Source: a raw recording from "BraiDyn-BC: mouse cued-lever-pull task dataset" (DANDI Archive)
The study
25 mice were trained over 15 sessions to pull a lever with the right forelimb within 1 s of a tone and hold it for water. The collection was made to relate cortex-wide activity to movement and to behavioural change during learning.

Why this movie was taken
It is one task excerpt of many, not chosen for its content. Awake, head-fixed, water-restricted male VG1-GC#105 (VGluT1-Cre::Ai162, 138 days old), day 9. GCaMP6s in excitatory neurons reports population calcium, imaged through intact skull; olfactory bulbs top, visual cortex bottom, left hemisphere left. Left panel: blue-excited fluorescence, fixed contrast. Right panel: blue minus violet dF/F against each pixel's 25th percentile in this clip, -18.8% (black) to +21.2% (white); brighter means more active, but some blood-flow signal remains on vessels. 199 frames, 0-59.4 s, about 0.3 s apart, each averaging 9 raw frames, so brief events blur. No spatial scale; no bleaching correction. Tones (0.2 s): successful pull 8.5, 54.6 s; too-short pull 45.7 s; missed 3.9, 14.3, 18.6, 23.5, 31.4, 36.1, 40.8, 50.2 s. Water: 9.0, 55.2 s. Lever pulls, licks and body movement were also logged, some outside trials.

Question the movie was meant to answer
How, if at all, does activity across dorsal cortex change around tones, pulls, licks, water and body movement, and where?

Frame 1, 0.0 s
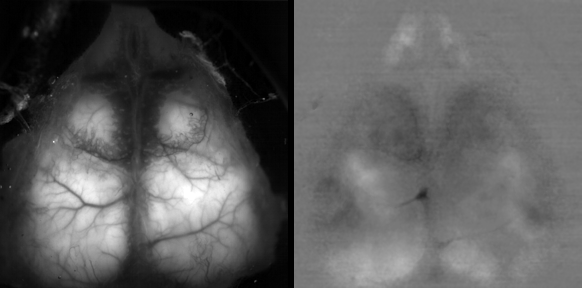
The dorsal cortex of an awake mouse is in view through intact skull: olfactory bulbs in front, then frontal motor, somatosensory, retrosplenial and visual areas. Glutamatergic neurons carry GCaMP6s, so each region reports pooled calcium, probably weighted toward superficial layers. The two excitation channels are probably exchanged in this clip: the raw image is 6-8 times dimmer than in other sessions, including this mouse's own, and its changes trail the other channel's by about 0.9 s, as absorption by blood would. I therefore read a falling corrected signal as more activity and a rising one as less, opposite to the label.

In other work, frontal and sensory signals accompany the task, and movement activity spreads across dorsal cortex [PMC8324299]. A right-forelimb pull should favour left forelimb areas; licking and body movement should recruit both sides.

No tone has sounded, but the lever log shows a self-initiated pull (0.0-0.3 s) with lick contacts (0.1-0.3 s). Frontal motor and lateral cortex are already active on both sides while visual cortex is quiet, which fits that movement. The midline wedge follows a vein, so it probably reports blood or slight brain shift.

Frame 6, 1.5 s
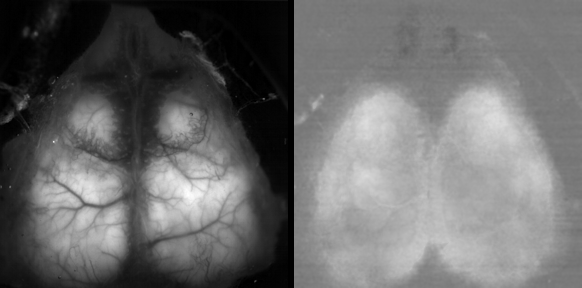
Excitatory activity passes from frontal motor cortex to somatosensory and parietal cortex as the self-initiated pull ends, then nearly all dorsal cortex falls quiet. With the sign reversed, frontal areas fade from 0.3 s while the paired limb somatosensory cores, and an oblique strip behind the left one, strengthen to a peak at 0.6 s, about twice their level at 0.0 s. Visual cortex joins only weakly. By 1.2-1.5 s frontal and lateral areas are at their low level and only right parietal cortex lags.

No tone has sounded, so the task cue cannot be the cause. The lever and lick contacts of 0.0-0.3 s and raised body movement make this a probable movement response: motor output first, then sensory feedback from the limbs and trunk, with thalamic and corticocortical input both possible. Both sides take part, so it is not confined to the pulling forelimb's cortex.

The olfactory bulbs peak later, at 0.9 s, perhaps through sniffing during the movement. The midline wedge vanished within 0.3 s, so blood or slight motion is likelier than neurons there, and the rapid quietening may carry a blood component.

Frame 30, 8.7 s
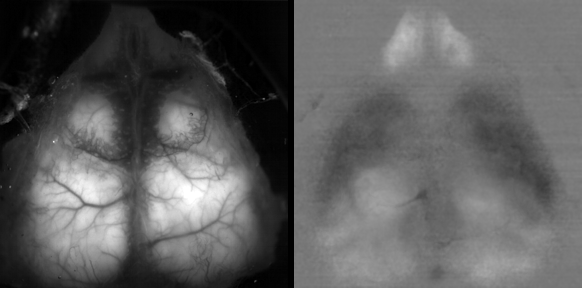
Cortex rests after the first movement, then frontal motor and lateral cortex become active together as the mouse begins its cued pull. Activity is minimal near 2.1 s. A weak, brief activation at 3.3 s precedes the missed tone of 3.9 s. From 4.2 s only anterolateral frontal cortex stays moderately active, possibly after that tone, while somatosensory cortex falls quieter to 5.1 s. Little body movement is logged from 4 to 8 s.

At 7.2-7.5 s four mirror-image patches activate, two frontal and two lateral, while visual cortex is quiet. They are probably whisker motor and barrel cortex, which are strongly connected in mice [PMC10860602], so whisking or a spontaneous network event could drive them; whiskers were not recorded. The lateral patches subside by 8.4 s, leaving frontal cortex only mildly active.

By 8.7 s a frontal-to-lateral band on both sides has strengthened sharply, 0.2 s after the successful trial's tone and 0.1 s after pull onset. The tone, the motor command and lick contacts from 8.7 s are too close to separate. The olfactory bulbs are quiet, and the midline vein reappears, probably through blood or brain shift.

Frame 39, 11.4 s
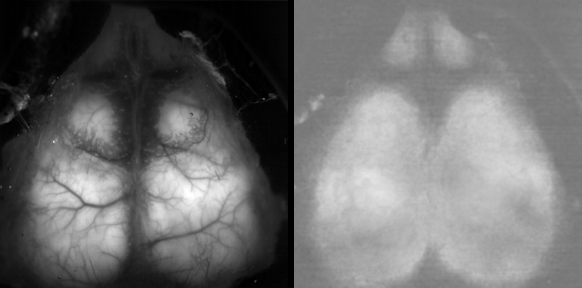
Around the rewarded pull, excitatory activity travels from frontal motor cortex into limb somatosensory, parietal and visual cortex. Frontal areas peak at 8.7 s and are already declining when water arrives at 9.0 s. Lateral cortex is strongest at 9.0-9.3 s. The paired somatosensory cores climb to a peak at 9.3-9.6 s, 0.7-1.0 s after pull onset, with a left posterolateral strip and visual cortex joining at 9.6 s. Frontal cortex has become quiet by 9.9-10.2 s while the posterior areas are still active.

The order suggests a motor command followed by sensory feedback and the broad signal that movement sends across cortex. Lick contacts are logged only from 8.7 to 9.1 s, beginning before the water, so drinking did not start it. Left forelimb cortex rises slightly more than right, but their peaks are almost equal, so drive specific to the right forelimb is weak at best.

The olfactory bulbs peak last, at 9.9 s, perhaps through sniffing. A weaker posterior rebound at 10.8 s, stronger on the right, is the only other activity before nearly all cortex settles by 11.4 s. Delayed blood flow may deepen that quiet phase.

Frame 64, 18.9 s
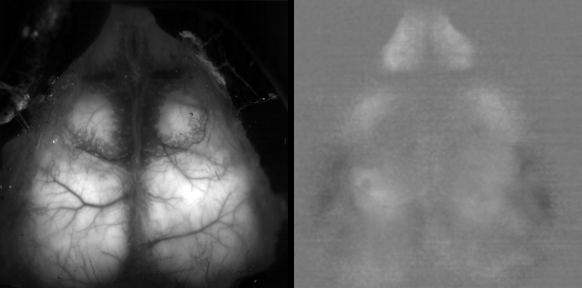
After the rewarded trial the cortex rests, and activity returns as small paired patches in frontal and lateral cortex. Somatosensory areas are quietest at 12.0-12.9 s. Medial frontal foci then activate on both sides from 13.2 s, spreading to anterolateral frontal cortex by 14.7-15.0 s. This began before the missed 14.3 s tone and grows only slightly after it, so a clear tone response is not seen. Visual cortex and the bulbs stay quiet, and almost no body movement is logged from 12 to 18 s.

Between 15.6 and 18.3 s paired lateral patches appear and fade several times with the frontal pair, most clearly at 16.8, 17.4 and 18.3 s. This is the pattern of 7.5 s, so probably whisker motor and barrel cortex co-activate in a still animal, through small whisker movements or spontaneous network activity.

By 18.9 s, 0.3 s into the next missed trial, the balance shifts: somatosensory, parietal and visual cortex begin to activate on both sides while frontal activity holds or eases. A tone response, a movement or both could start this. The thin left-sided line follows a vein, so it is probably blood or motion.

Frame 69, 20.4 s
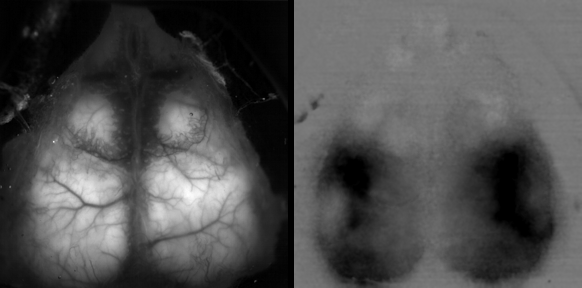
Somatosensory, parietal and visual populations activate strongly after the missed 18.6 s tone, while frontal cortex first falls quiet. Activity builds from 18.9 s, leads in a right parietal-somatosensory focus at 19.5 s, spreads into a right-sided strip by 20.1 s and reaches the left anterior somatosensory region by 20.4 s. The display has bottomed out in the cores, so the true peak is hidden. Frontal cortex is near its quiet level at 19.5-19.8 s and moderately active again by 20.4 s.

The mouse did not pull in time, yet it was not still: body movement rises above the session average in this interval and lick contacts begin at 20.0 s. The posterior activation starts earlier than those contacts, so body movement and its sensory feedback are the likeliest drive, with the tone as a possible trigger. Water is not required. Earlier missed tones, when the animal was still, were not followed by such activation.

Unlike the rewarded trial, no strong frontal activation precedes it, which suggests a different movement from a pull. The olfactory bulbs become mildly active. Tissue beyond the skull edge also changes, so brain shift or blood may add to the fastest steps.

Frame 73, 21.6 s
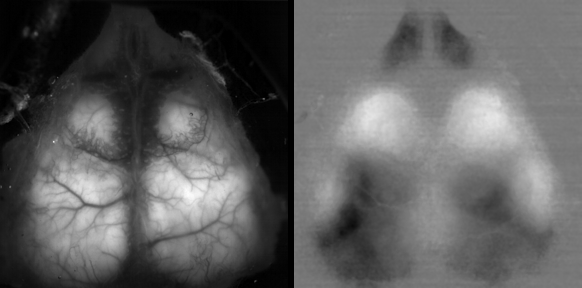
Limb somatosensory, parietal and visual populations stay strongly active while frontal and lateral cortex fall quiet, as the mouse keeps moving. The paired cores remain at or near the display limit until 21.3 s, longer and more fully on the left. Frontal areas decline from 20.7 s and are quiet by 21.3-21.6 s, and lateral cortex follows, more completely on the right. By 21.6 s the activation has shrunk from its frontal and lateral edges, leaving a right parietal core and a left posterolateral strip, while midline, probably retrosplenial, cortex is quieter.

No tone, pull or water falls here; lick contacts ended at 20.5 s. Logged body movement averages about twice the session mean from 20 to 22 s, so sustained posture or limb movement is the best-supported cause, through proprioceptive and touch input or the arousal that accompanies movement. Frontal cortex need not stay active for posterior activity to persist.

The olfactory bulbs activate abruptly at 20.7 s, peak by 21.0 s and remain active. They follow posterior cortex and movement rather than frontal cortex, which would fit sniffing. So sudden a step may include blood or motion.

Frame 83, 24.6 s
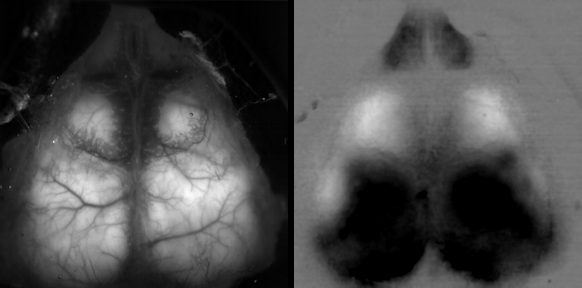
Somatosensory activity dips briefly, then returns stronger and spreads back through parietal and visual cortex during the most vigorous movement so far. The cores fall by 21.9 s, climb again from 22.2 s and reach the display limit by 23.1 s on the left. A left posterolateral region joins by 23.4 s, and visual areas on both sides by 24.6 s, when almost the whole posterior cortex is active. Frontal cortex is only mildly active near 22.5 s and then quiet; the right lateral region rejoins at the end as the left stays quiet.

Lick contacts at 22.4-22.8 s accompany the return, and body movement averages about three times the session mean from 22 to 24 s. The missed 23.5 s tone falls on an activation already under way, so it cannot have started it. Movement-driven input and arousal fit best, with recruitment spreading from limb to visual areas over about 2 s.

The bulbs rise with the posterior cortex, to near their earlier peak by 24.0 s. Midline veins stand out at 22.2-22.5 s, probably from movement-related brain shift or blood, and the saturated display hides how far activity rose.

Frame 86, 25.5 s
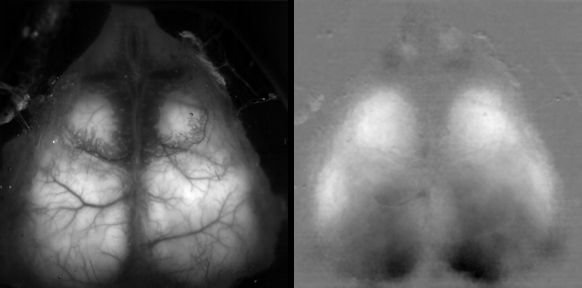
The movement-linked posterior activation subsides, retreating from frontal-facing, lateral and midline edges toward visual cortex. At 24.9 s somatosensory, parietal and visual areas are still at or near the display limit, more continuously on the right. Between 25.2 and 25.5 s the somatosensory cores lose well over half of their signal and midline, probably retrosplenial, cortex most of its own. Medial visual cortex is the last clearly active area, stronger on the right. Frontal and lateral cortex drop to their quietest level by 25.5 s.

The log gives a brief lever movement at 24.7 s outside the response window, and body movement remains above average, so activity is ending during or just after self-initiated action. Loss of sensory and thalamic drive with renewed local inhibition is the simplest reading. Visual cortex may outlast the rest because arousal or eye and body movement drives it differently from touch, but that is a guess.

A fall this large in 0.6 s is quick for GCaMP6s, whose decay is slow. The bulbs decline over the same frames, so delayed blood flow or slight motion may exaggerate it across regions.

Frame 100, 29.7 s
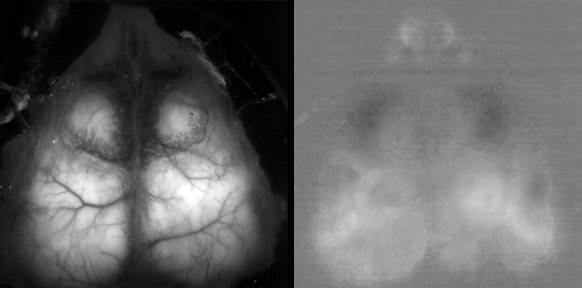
Posterior cortex activates once more and then quietens as the mouse stops moving, leaving mostly anterolateral frontal activity. At 25.8 s, as the lever moves, the outer frontal areas rise abruptly on both sides. Somatosensory and visual cortex follow to a second, smaller peak at 26.4 s, strongest in a right posterolateral patch, close to another lever contact at 26.3 s. By 27.0-27.3 s nearly all of this has gone. A weaker episode at 27.6-27.9 s, just after the last contact at 27.4 s, again joins outer frontal with visual cortex and a left somatosensory remnant.

No tone or water falls here. Repeated short lever movements and above-average body movement until 28 s make self-initiated action the likely drive. The outer-frontal-then-posterior order partly matches the pulls, though 0.3 s frames cannot fix a delay for each touch.

From 28.5 s somatosensory and then visual cortex become quiet as logged movement drops, while anterolateral frontal cortex remains intermittently active to 29.7 s. The bulbs stay moderately active through 28.2 s and then ease, once more following posterior cortex.

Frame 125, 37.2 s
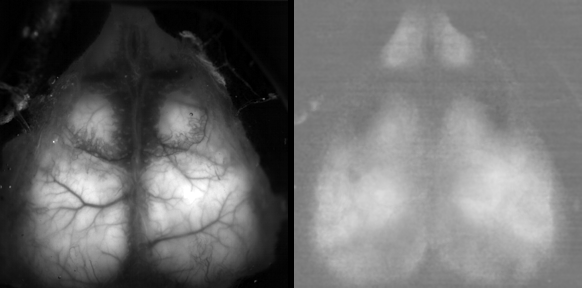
Excitatory populations show several modest activations that neither missed tone sets in motion. At 30.0-30.6 s anterolateral frontal cortex, then limb somatosensory and lateral cortex, activate on both sides, stronger in left somatosensory cortex, and fade by 31.2 s. The 31.4 s tone brings only a slight frontal rise at 31.5 s, and by 32.1 s most areas are quiet. Somatosensory foci then build from 32.7 to 33.9 s, more on the left, while frontal cortex is quiet. This could be a delayed response, but small unlogged movement is as likely.

At 34.8 s a weak form of the four-patch pattern appears, consistent with whisker motor and barrel cortex working together. A left somatosensory focus is active from 35.4 to 36.0 s, just before the 36.1 s tone, and declines afterwards, so that tone did not cause it. By 37.2 s only anterolateral frontal cortex is rising and somatosensory cortex is quiet.

The left-sided emphasis without a pull shows that such asymmetry need not mean right-forelimb action. The bulbs are moderately active near 33-34 s and quieter by 35.7 s. Logged body movement stays below average throughout, matching the smaller posterior activations.

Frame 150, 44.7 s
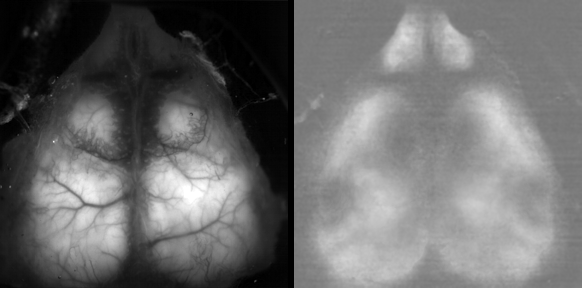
Frontal activity gives way to one broad, movement-linked activation, followed by rest that the missed 40.8 s tone does not interrupt. Anterolateral frontal cortex is active at 37.5 s and, with lateral cortex, at 38.1 s. By 39.0-39.3 s limb somatosensory and parietal cortex are active on both sides as frontal cortex falls quiet, the same front-to-back order seen around pulls. The only notable body movement of this interval, about the session average, is logged from 38 to 40 s. The bulbs rise at 39.3 s, just after the somatosensory areas.

From 40.2 to 42.0 s cortex is quiet or nearly so. Nothing activates in the second after the 40.8 s tone; most regions instead reach their lowest activity at 41.7-42.0 s. The mouse may have been disengaged, or the tone response may be too weak to see here.

Frontal cortex then activates at 42.3-42.6 s and again at 43.2-43.5 s, with lateral cortex joining. At 44.4 s medial frontal and lateral areas are active together, and by 44.7 s this has faded. Almost no body movement is logged, so these frontal-lateral events can occur at rest, perhaps with whisking.

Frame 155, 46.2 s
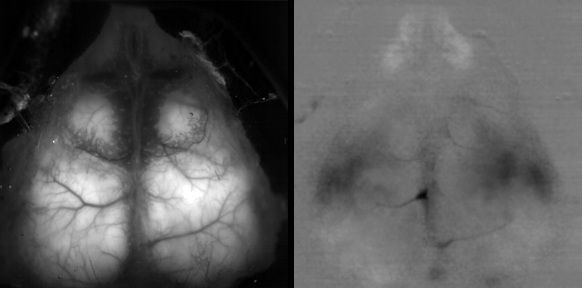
Frontal and lateral cortex become active in a still animal, and the too-short pull then adds limb somatosensory cortex. Frontal areas activate by 45.0 s and lateral patches by 45.3 s, forming the four-patch pattern, probably whisker motor with barrel cortex, at 45.6 s. The 45.7 s tone comes later, and almost no movement is logged from 44 to 46 s, so this is a pre-tone state: whisking, readiness or chance could produce it. A rise within 0.3 s is readily reported by GCaMP6s.

By 45.9 s, as the lever moves and lick contacts begin, the patches have joined into frontal-to-lateral bands and the somatosensory foci have begun to activate. By 46.2 s somatosensory activity has strengthened on both sides, frontal cortex has started to ease, and posterior cortex and the bulbs are beginning to join. The first rewarded trial followed the same order, which fits a motor command followed by sensory feedback from a pull.

Left and right respond almost equally, so no drive confined to the pulling forelimb's cortex is visible. Midline veins stand out, probably through blood or movement-related brain shift.

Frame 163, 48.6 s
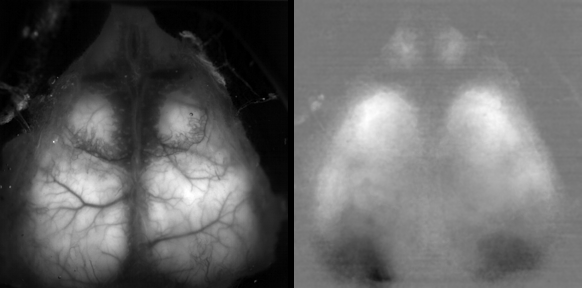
Somatosensory activation completes the too-short pull's sequence, and posterior cortex then stays active while frontal cortex falls quiet. Limb somatosensory cores peak on both sides at 46.8 s, 0.9 s after pull onset, followed by parietal, visual and bulbar activity at about 47.1 s. Frontal cortex is quiet from 47.1 s and keeps falling, and lateral cortex declines to near its quiet level by 47.4 s.

The rewarded trial showed the same order and nearly the same delays, so water is not required. Logged lick contacts stopped at 46.5 s, whereas body movement is above the session average from 46 to 48 s. Movement and its sensory consequences therefore explain the later activity better than drinking. The peaks are again nearly symmetric.

A second, smaller posterior activation follows from 48.0 s: somatosensory and posterolateral areas on both sides are active at 48.0-48.3 s, and visual cortex remains active at 48.6 s, most in its left posteromedial part, while frontal cortex is at its quietest. This could reflect continued movement or arousal outlasting the pull. The bulbs peak at 47.1 s and then ease, following posterior rather than frontal cortex.

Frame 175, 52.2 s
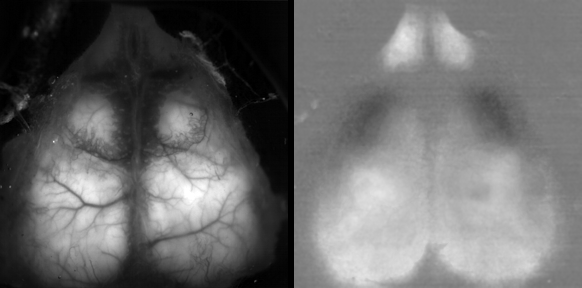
The activity that followed the too-short pull ends, and anterolateral frontal cortex begins to flicker on and off in a mostly quiet brain. By 49.2 s frontal, lateral and somatosensory cortex are at or below their quiet level and only left visual cortex is still slightly active. At 49.8 s anterolateral frontal areas activate on both sides with weaker somatosensory and right posterolateral activity. They ease by 50.4 s.

The missed 50.2 s tone is followed by another anterolateral frontal rise at 50.7-51.0 s, with modest lateral and somatosensory activity that lingers in a right parietal-somatosensory patch at 51.3 s. A weak tone response is possible, but a similar frontal rise occurred at 49.8 s without a tone. By 51.6 s frontal cortex is nearly quiet, and by 51.9-52.2 s it is active again while somatosensory and visual cortex are quiet.

Logged body movement is below average, which fits the weak posterior signal. The frontal fluctuations could reflect small orofacial or whisker movements, or network events. The bulbs remain quiet throughout. Changes of this size within 0.3 s may carry some blood or motion.

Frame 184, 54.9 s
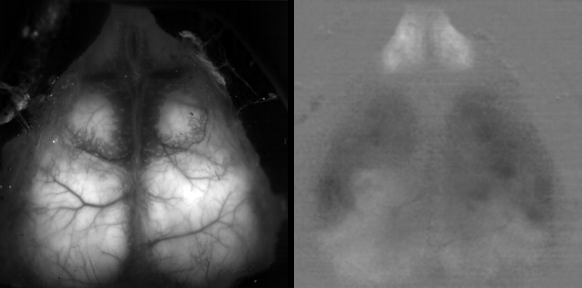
Frontal motor cortex is active before the second rewarded trial, and somatosensory cortex joins as the mouse pulls. Apart from a dip at 53.1 s, anterolateral frontal areas stay active from 52.2 s. From 53.4 s the activity spreads medially on both sides, with lateral, probably barrel, patches at 53.7 and 54.3 s. Limb somatosensory and visual cortex remain mostly quiet, and little movement is logged until 54 s. This frontal-lateral state precedes the 54.6 s tone, so the cue did not create it.

By 54.9 s, just after the lever starts to move at 54.8 s and as lick contacts begin, limb somatosensory cortex has activated on both sides, slightly more on the right, and visual cortex weakly. Water has not arrived, so reward cannot explain this. Frontal activity holds rather than jumping, because it was already high.

All three pulled trials now begin with frontal and lateral activity before strong somatosensory recruitment, which suggests motor preparation or readiness. A similar state also preceded the missed 14.3 s tone without movement, so it does not guarantee a pull. The right-sided emphasis gives no sign of left forelimb-selective drive. The bulbs are still quiet.

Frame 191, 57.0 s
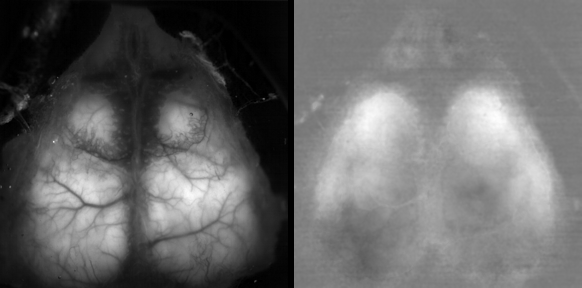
The second rewarded pull repeats the front-to-back sequence, stretched over a longer movement. Frontal cortex declines from 55.2 s, just as water arrives, and is quiet by 56.1 s. Limb somatosensory cortex stays active on both sides through 55.8 s, peaks at 56.1 s, and is joined by posterolateral and visual cortex at 56.1-56.4 s. By 57.0 s most of this has subsided, more slowly in right somatosensory cortex, while frontal and lateral cortex are at their low level.

The lever is held from 54.8 to 55.6 s, twice as long as in the first rewarded trial, and somatosensory activity peaks 1.3 s after onset rather than 0.7-1.0 s. That fits sensory activity tied to the hold and release, or to the body movement that continues after them, though two trials cannot prove it. Lick contacts end at 55.6 s, so later activity is not matched to logged drinking.

Right somatosensory cortex slightly exceeds left, opposite to what right-forelimb feedback alone predicts. The bulbs activate last, at about 56.7 s. Midline veins stand out sharply at 55.5 s, probably from movement-related brain shift or blood.

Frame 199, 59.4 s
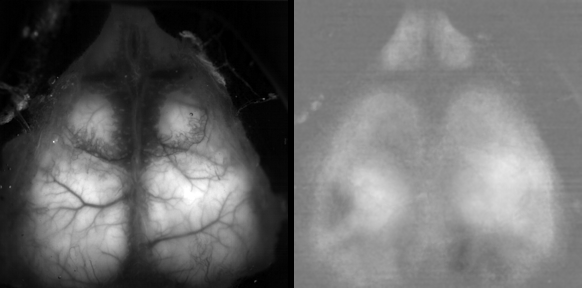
Excitatory populations end the second rewarded sequence in a deep quiet phase, after which small paired areas reactivate. By 57.9 s almost all cortex is at its low level, most strongly in frontal and forelimb areas, nearly 3 s after water. The first rewarded trial and the opening self-initiated pull ended the same way, so this follows movement rather than reward. It may be reduced excitation after the movement, but delayed blood flow could deepen it.

At 58.5 s medial frontal cortex activates abruptly on both sides, more on the left, with midline, probably retrosplenial, cortex and a left lateral-to-posterolateral area. At 58.8 s left somatosensory cortex joins weakly. The frontal and retrosplenial activity mostly fades by 59.1 s, and right medial visual cortex is mildly active at 59.4 s. Little body movement is logged, so this resembles the resting medial frontal event near 13.5 s more than a pull, though blood or motion may sharpen it.

The bulbs are quiet from 57.6 s. Across the clip, strong somatosensory, visual and bulbar activity appears when the animal moves, with or without a tone, whereas frontal and lateral patches also occur at rest.

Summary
This clip's blue and violet channels are probably exchanged, so falling corrected signal is read as rising activity. Its raw image is 6-8 times dimmer than in five other sessions; its changes lag the other channel by about 0.9 s, where theirs lead; and its signal is skewed downward, theirs upward. Read this way, excitatory neurons follow movement. Around each pull, bilateral frontal motor and lateral cortex are active first, limb somatosensory cortex peaks 0.6-1.3 s after pull onset, visual cortex and the olfactory bulbs peak with it or soon after, and frontal cortex then falls quiet (0.0-2.1, 8.7-10.5, 45.6-48.6, 54.6-57.9 s). The first pull was self-initiated. The strongest posterior activation, at 20-25 s, coincided with the most body movement and bouts of lick contacts, without a successful pull. At rest, frontal and lateral patches, probably whisker motor and barrel cortex, activated together (7.5, 16.8, 17.4, 45.6 s). Blood or brain shift may sharpen the fastest changes.

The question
Mostly yes. Limb somatosensory, visual, retrosplenial and bulbar activity rose with logged body movement (rank correlations 0.74-0.88 over thirty 2-s bins); frontal activity did not (-0.42). All three pulled trials raised somatosensory signal, by 12-17% on average in the following second. Missed tones gave no consistent response (-11 to +14%); the largest followed the 18.6 s tone, when the mouse also moved. Water was not required, since the too-short pull and the self-initiated pull shared the sequence. Left and right responded nearly equally, so activity specific to the right forelimb was not seen. Lick contacts overlapped pulls too closely to separate the two. Cause cannot be assigned from three cued pulls, and if the channels are not exchanged, every direction of change reverses.

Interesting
1. The labelled polarity conflicts with the signal's own behaviour. I am fairly confident the channels are exchanged. Check illumination timing in the raw recording and recompute; somatosensory responses to touch or movement should then be positive.

2. Frontal and lateral cortex were active before the 45.7 and 54.6 s tones that led to pulls, more weakly before 8.5 s, but also before a missed one (14.3 s). This could be whisking, readiness or chance. Low confidence. Film the whiskers and test whether pre-tone frontal signal predicts pulling across sessions.

3. The bulbs followed posterior cortex (correlation about 0.77), not frontal cortex (-0.31), and peaked 0.3-0.6 s after somatosensory cortex around pulls. Sniffing during movement could drive them, but they are dim, so blood or motion could contribute. Record respiration and repeat in GFP-expressing mice.

